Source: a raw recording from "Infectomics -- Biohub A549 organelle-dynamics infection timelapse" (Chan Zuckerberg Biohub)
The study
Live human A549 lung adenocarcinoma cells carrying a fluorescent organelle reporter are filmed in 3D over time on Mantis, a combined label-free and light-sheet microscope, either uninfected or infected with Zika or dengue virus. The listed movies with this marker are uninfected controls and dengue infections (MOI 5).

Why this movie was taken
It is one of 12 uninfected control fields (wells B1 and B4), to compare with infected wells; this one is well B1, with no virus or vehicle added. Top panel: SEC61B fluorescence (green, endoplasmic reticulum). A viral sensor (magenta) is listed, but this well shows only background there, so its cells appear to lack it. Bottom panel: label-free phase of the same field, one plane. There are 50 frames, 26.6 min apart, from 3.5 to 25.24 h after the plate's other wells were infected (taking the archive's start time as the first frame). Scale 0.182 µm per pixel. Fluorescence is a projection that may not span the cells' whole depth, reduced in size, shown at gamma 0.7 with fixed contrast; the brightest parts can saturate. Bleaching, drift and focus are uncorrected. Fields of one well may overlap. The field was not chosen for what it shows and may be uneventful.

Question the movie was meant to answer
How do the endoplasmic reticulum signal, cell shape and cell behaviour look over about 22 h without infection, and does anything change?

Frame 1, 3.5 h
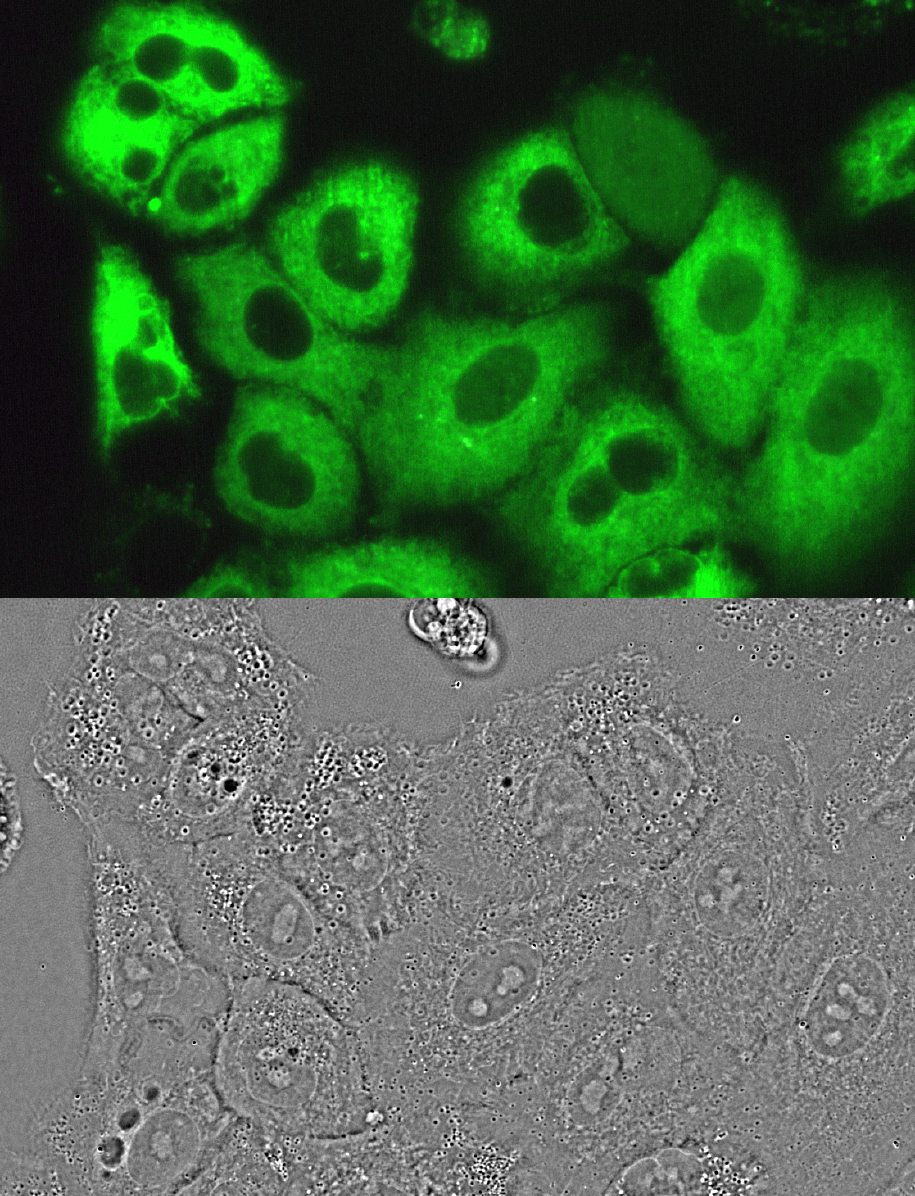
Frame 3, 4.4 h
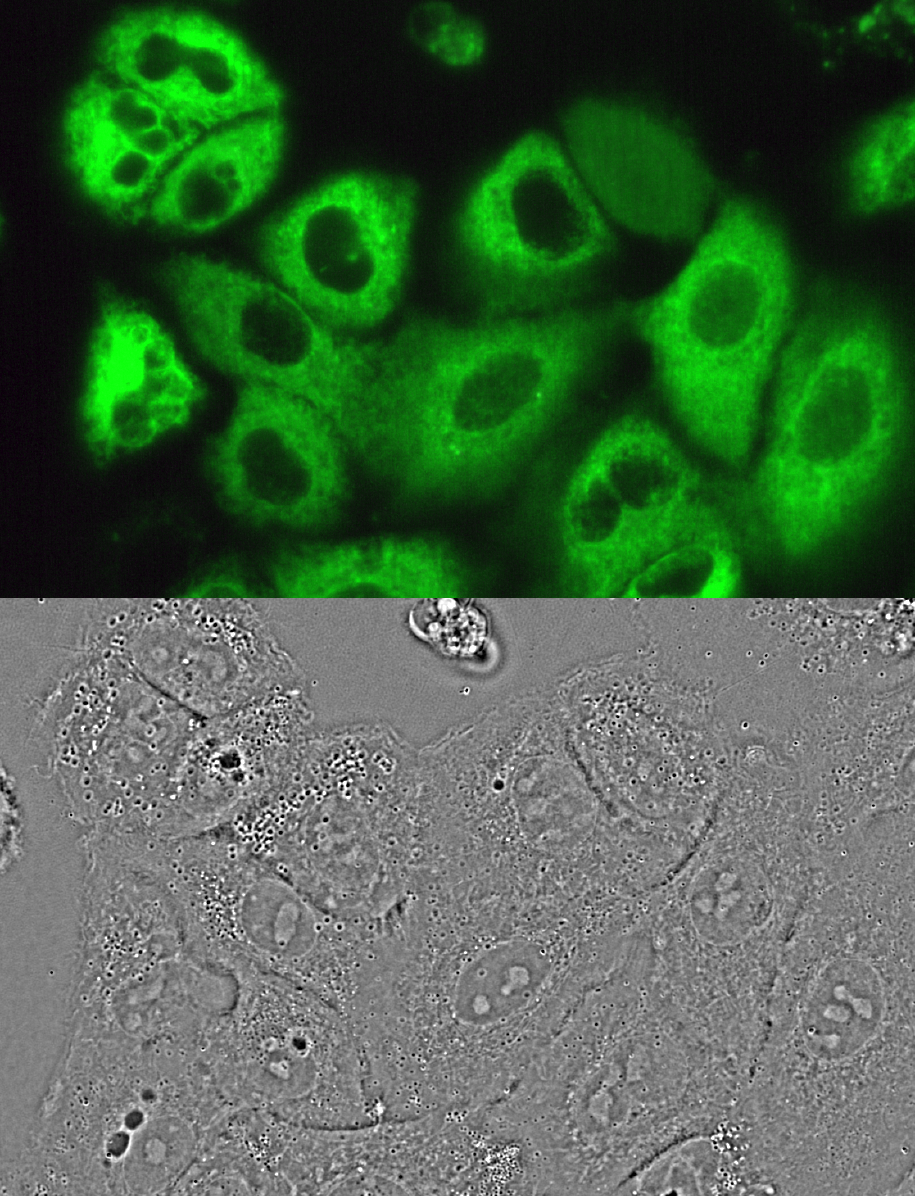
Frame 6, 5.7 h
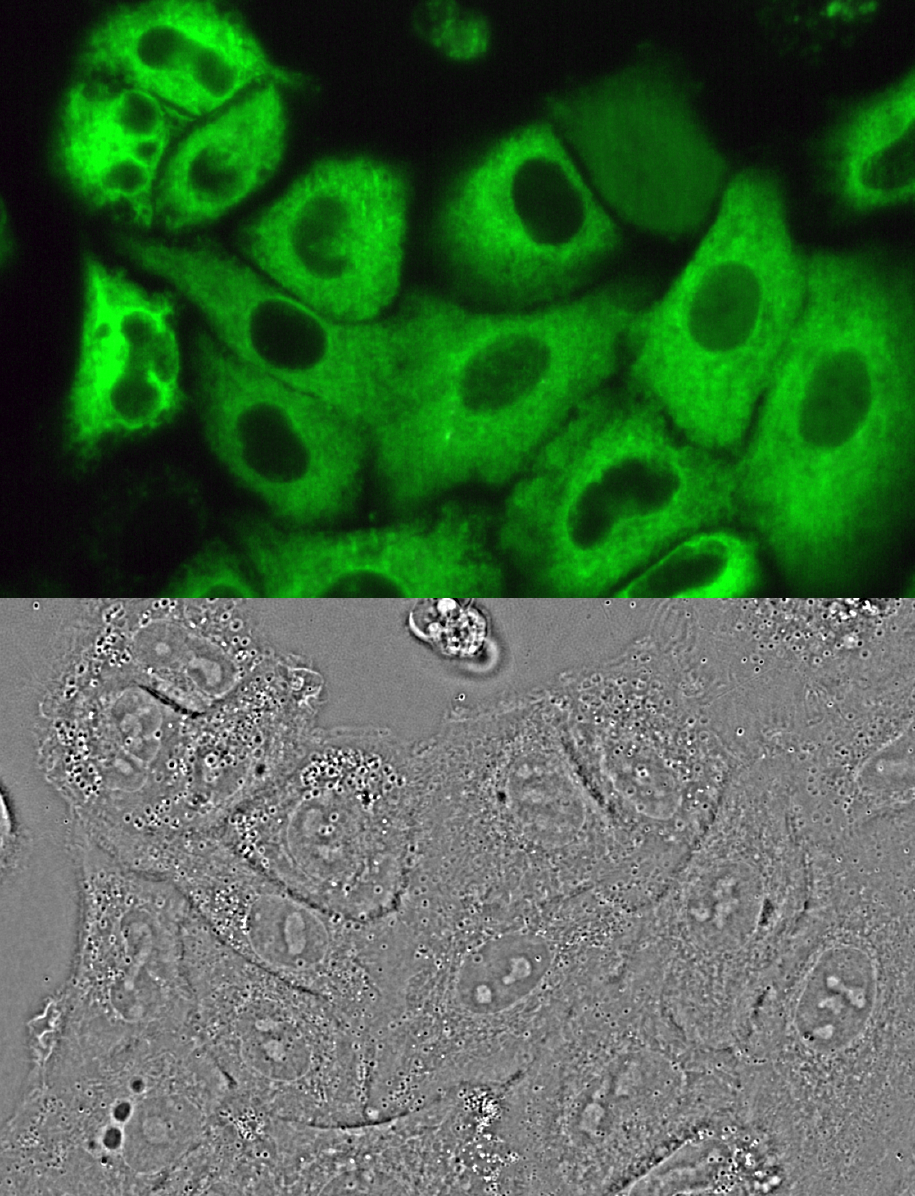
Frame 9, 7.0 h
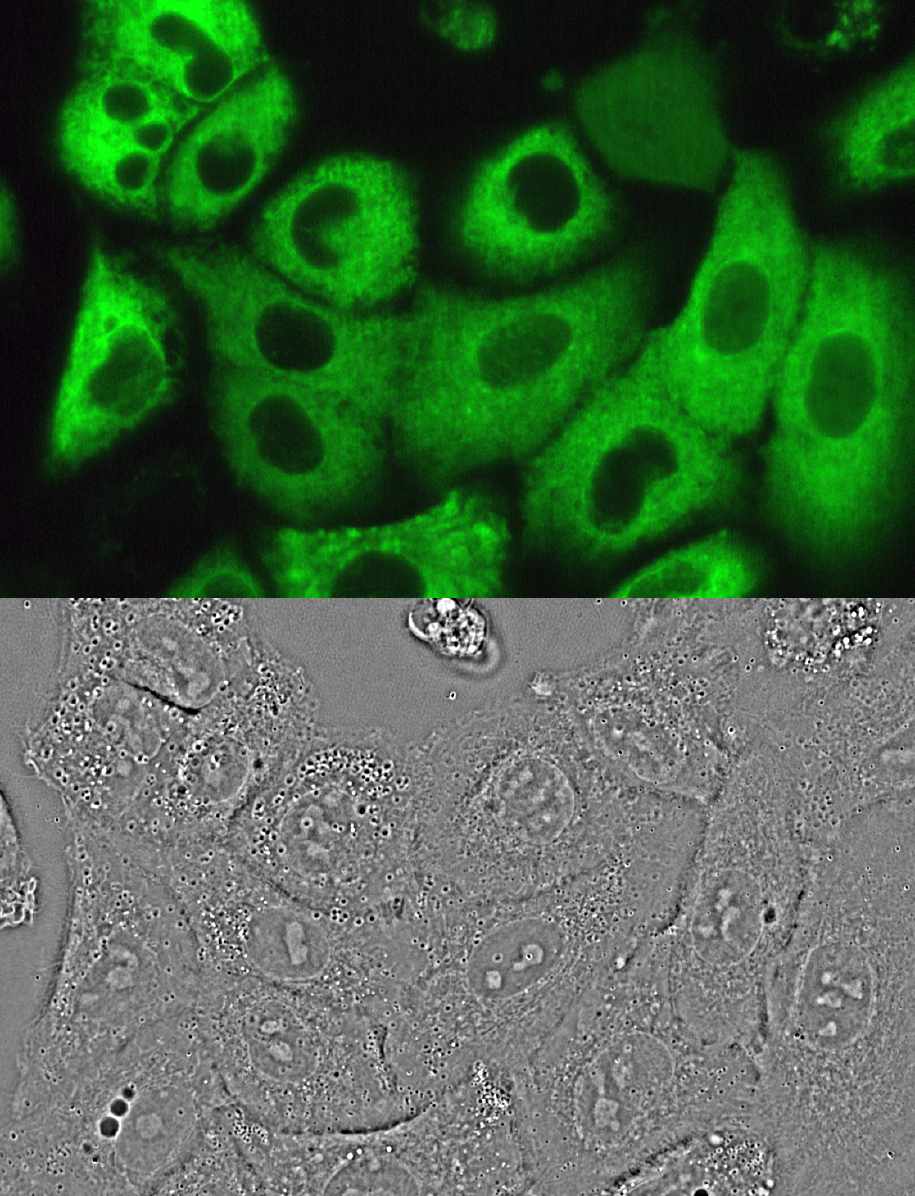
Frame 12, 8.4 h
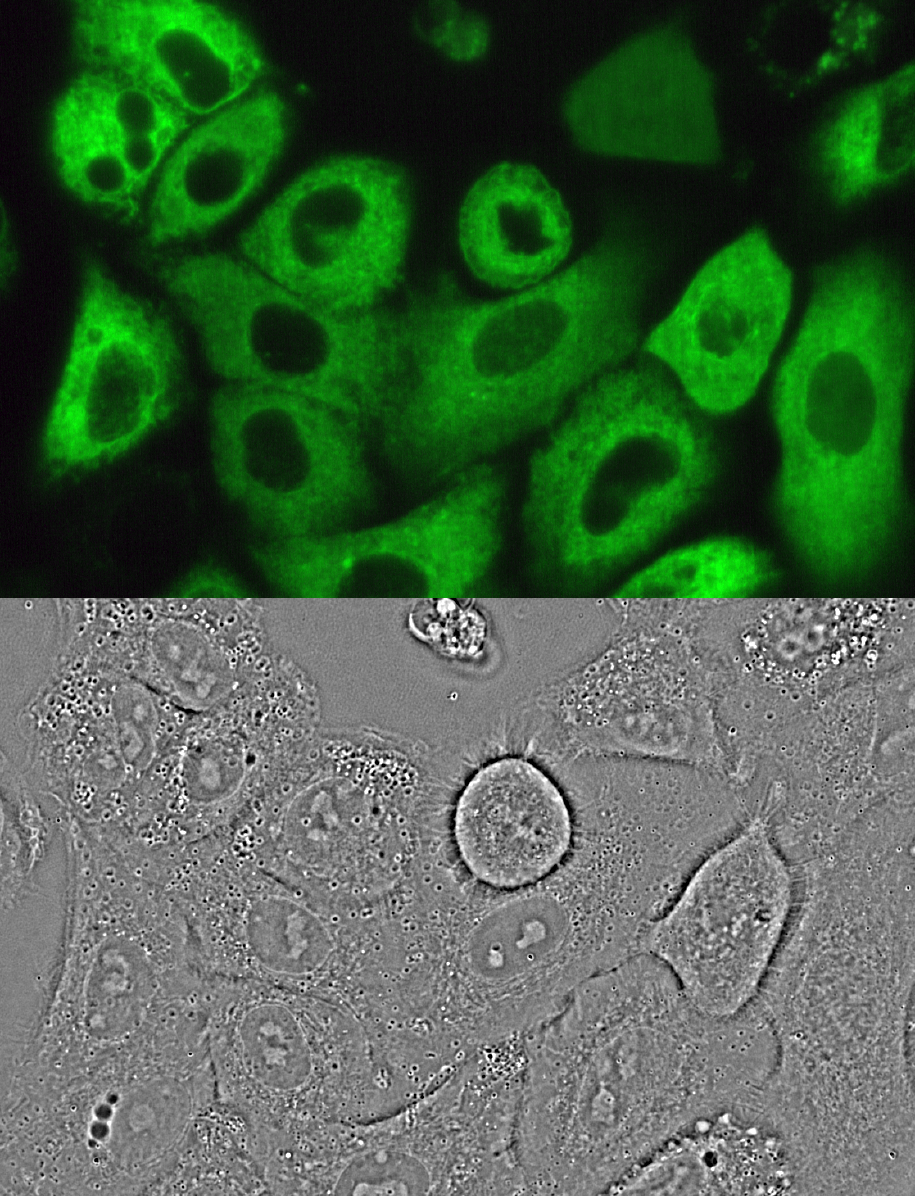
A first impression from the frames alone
Partial nuclear filling by the SEC61B reporter comes in grades and is passed to daughters. The notes treat one evenly labelled cell as an exception, but the frames suggest a graded series. Some cells have almost black nuclei and reticular ER (first, fourth and fifth dividers, bright edge cell). Others have only moderately dim nuclei and smooth, structureless cytoplasm (second and third dividers, lower right cell, central cell). One cell is even throughout. The type survives mitosis: the second and third pairs regain half-filled nuclei and keep them to 25.2 h, while the fourth pair beside them stays dark-nucleated. Their mitotic cells also differ: the smooth type forms only a small, blurred clearing, the other a coarse ER shell with a jagged clearing. Established: SEC61B is tail-anchored, so nuclear filling suggests free fluorophore, uninserted reporter, or ER above and below the nucleus in a thick projection. Inference: heritable differences in transgene copy, tag cleavage or membrane-insertion efficiency could set the grade. ER phenotyping of infected wells would then need sorting by type.

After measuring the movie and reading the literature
ER reporter cells keep type through one division
In an uninfected lung-cell line meant to light up only the endoplasmic reticulum, some cells also glow partly or wholly in the nucleus, and in 8 of 9 dividing cells measured in this field the daughters looked like their mother; why is untested.

SEC61B is a tail-anchored ER protein, so its reporter should leave the nucleus dark. In this uninfected field most cells do. After undoing the display gamma I measured nuclear over cytoplasmic signal in eight frames. Dark families have medians of 0.09-0.25; the second and third dividers, the central cell and their daughters 0.30-0.45; one dim lineage about 0.9. This fits three levels with touching edges better than a smooth series.

The level is kept through one division in 8 of 9 mothers: 3 of 3 half-filled, 1 of 1 even, 4 of 5 dark. The exception, K, gave daughters at 0.23-0.42 with textured, probably ER-covered, nuclei. The pairing test rests on five sister pairs and gives p=0.048. Individual dark cells also drift across the border early on (L from 0.36 to 0.06), so a single reading does not type a cell. Because only one division was followed, simple sharing of existing protein is not excluded, and "heritable" in the genetic sense is not shown.

The projection could produce part of this. ER above or below a nucleus raises the ratio, as in cell N; the projection's depth is unknown, and downsizing and video compression blur texture. These act on all cells of a frame, yet I1 stays dark beside half-filled F2 in five frames. Nuclear signal is lower where phase shows nucleoli in 4 of 7 half-filled and 0 of 6 dark nuclei, as nucleoplasmic fluorophore would be, but three daughters show almost nothing and no shuffled null was run. Single planes are needed.

The mitotic claim is largely unsupported. F clears shallowly, H clears as deeply as the dark type, and G was caught at a later stage.

Elsewhere, non-dark cells occur in 3 of 4 movies measured, including a dengue well, but one field may overlap this one, kinship there was judged from four frames, and the dengue-well pair drifts from 0.39/0.40 to 0.76/0.54.

High expression is not a sufficient cause, since the even cells are the dimmest. A mixed reporter population with soluble or partly soluble fluorophore is the likeliest account; the cause, whether cleavage, truncation, copy number or insertion, is untested, and the record does not describe the line. False-positive integration and heterogeneous transgene pools are known. The use is technical: ER measurements with this line should first check nuclear filling, since diffuse reporter could be mistaken for infection-induced change.

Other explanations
1. Carry-over: the existing protein is simply split between daughters, with no lasting difference. Each main-movie lineage was followed through one division only, so this is not excluded. Against it: clustered even cells in B4 suggest more than one generation. About 15% (with soluble fluorophore still true).
2. ER above or below the nucleus in the projection. True of N, probably K1/K2, and some frames of L and B. Against, for F/G/H: mostly smooth nuclei, 4 of 7 nucleolar anti-correlations, dark neighbours in the same frames. About 15% as the main cause.
3. Thickness or focus blur kept as cell shape. No single-plane data. Against: I1 beside F2, levels regained after rounding. About 10%.
4. High expression saturating insertion. Against: E is the dimmest (cytoplasm 0.11-0.24), and bright dark-nucleus cells exist (though saturated in frame 1). About 5%.
5. Autofluorescence for even cells. Against: seemingly unlabelled cells show puncta and a dark nucleus. Unlikely.
6. Viral effect: excluded as the cause in this uninfected field; not separated in the dengue well.

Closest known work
Nearest opened: PMC12346671 (passages): random integration makes false-positive fluorescent knock-in cells and is reduced by removing the start codon. Same kind of possible cause; differs in reporter (T2A-GFP) and has no lineage imaging in the passages read. PMC4582399 (opened, passages): GFP-Sec61b protein localises to ER; no soluble cell type in the passages read. PMC11037917 (opened, passages): random lentiviral integration gives heterogeneous, silencing-prone populations. PMC3086926 (search entry only): proteolysis frees GFP from fusions and misleads interpretation. PMC5702047 (search entry only): TRC40 knockout has a minor effect on endogenous tail-anchored proteins. Left as new: only the description, in this A549 SEC61B line, of three levels kept through one division in 8 of 9 mothers.

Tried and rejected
Post-mitotic refilling of the nucleus: F2 and G2 already read 0.33-0.35 at frame 14, and back-tracking lost F1, D2, I1 and I2, so no delay is claimed. Frame-14 clearing values for F and G were contaminated by background. J at frame 16 (0.92), F1 at frame 16 (0.62) and B1_002000 readings are probably misplaced seeds. Texture against N/C across cells: rho -0.41 (p=0.04), but texture follows brightness more (rho -0.55), so texture is not proof. Mother-daughter r=0.97 is driven by E; without E and K it is 0.91 on 6 lineages. A last search was refused by the limit.

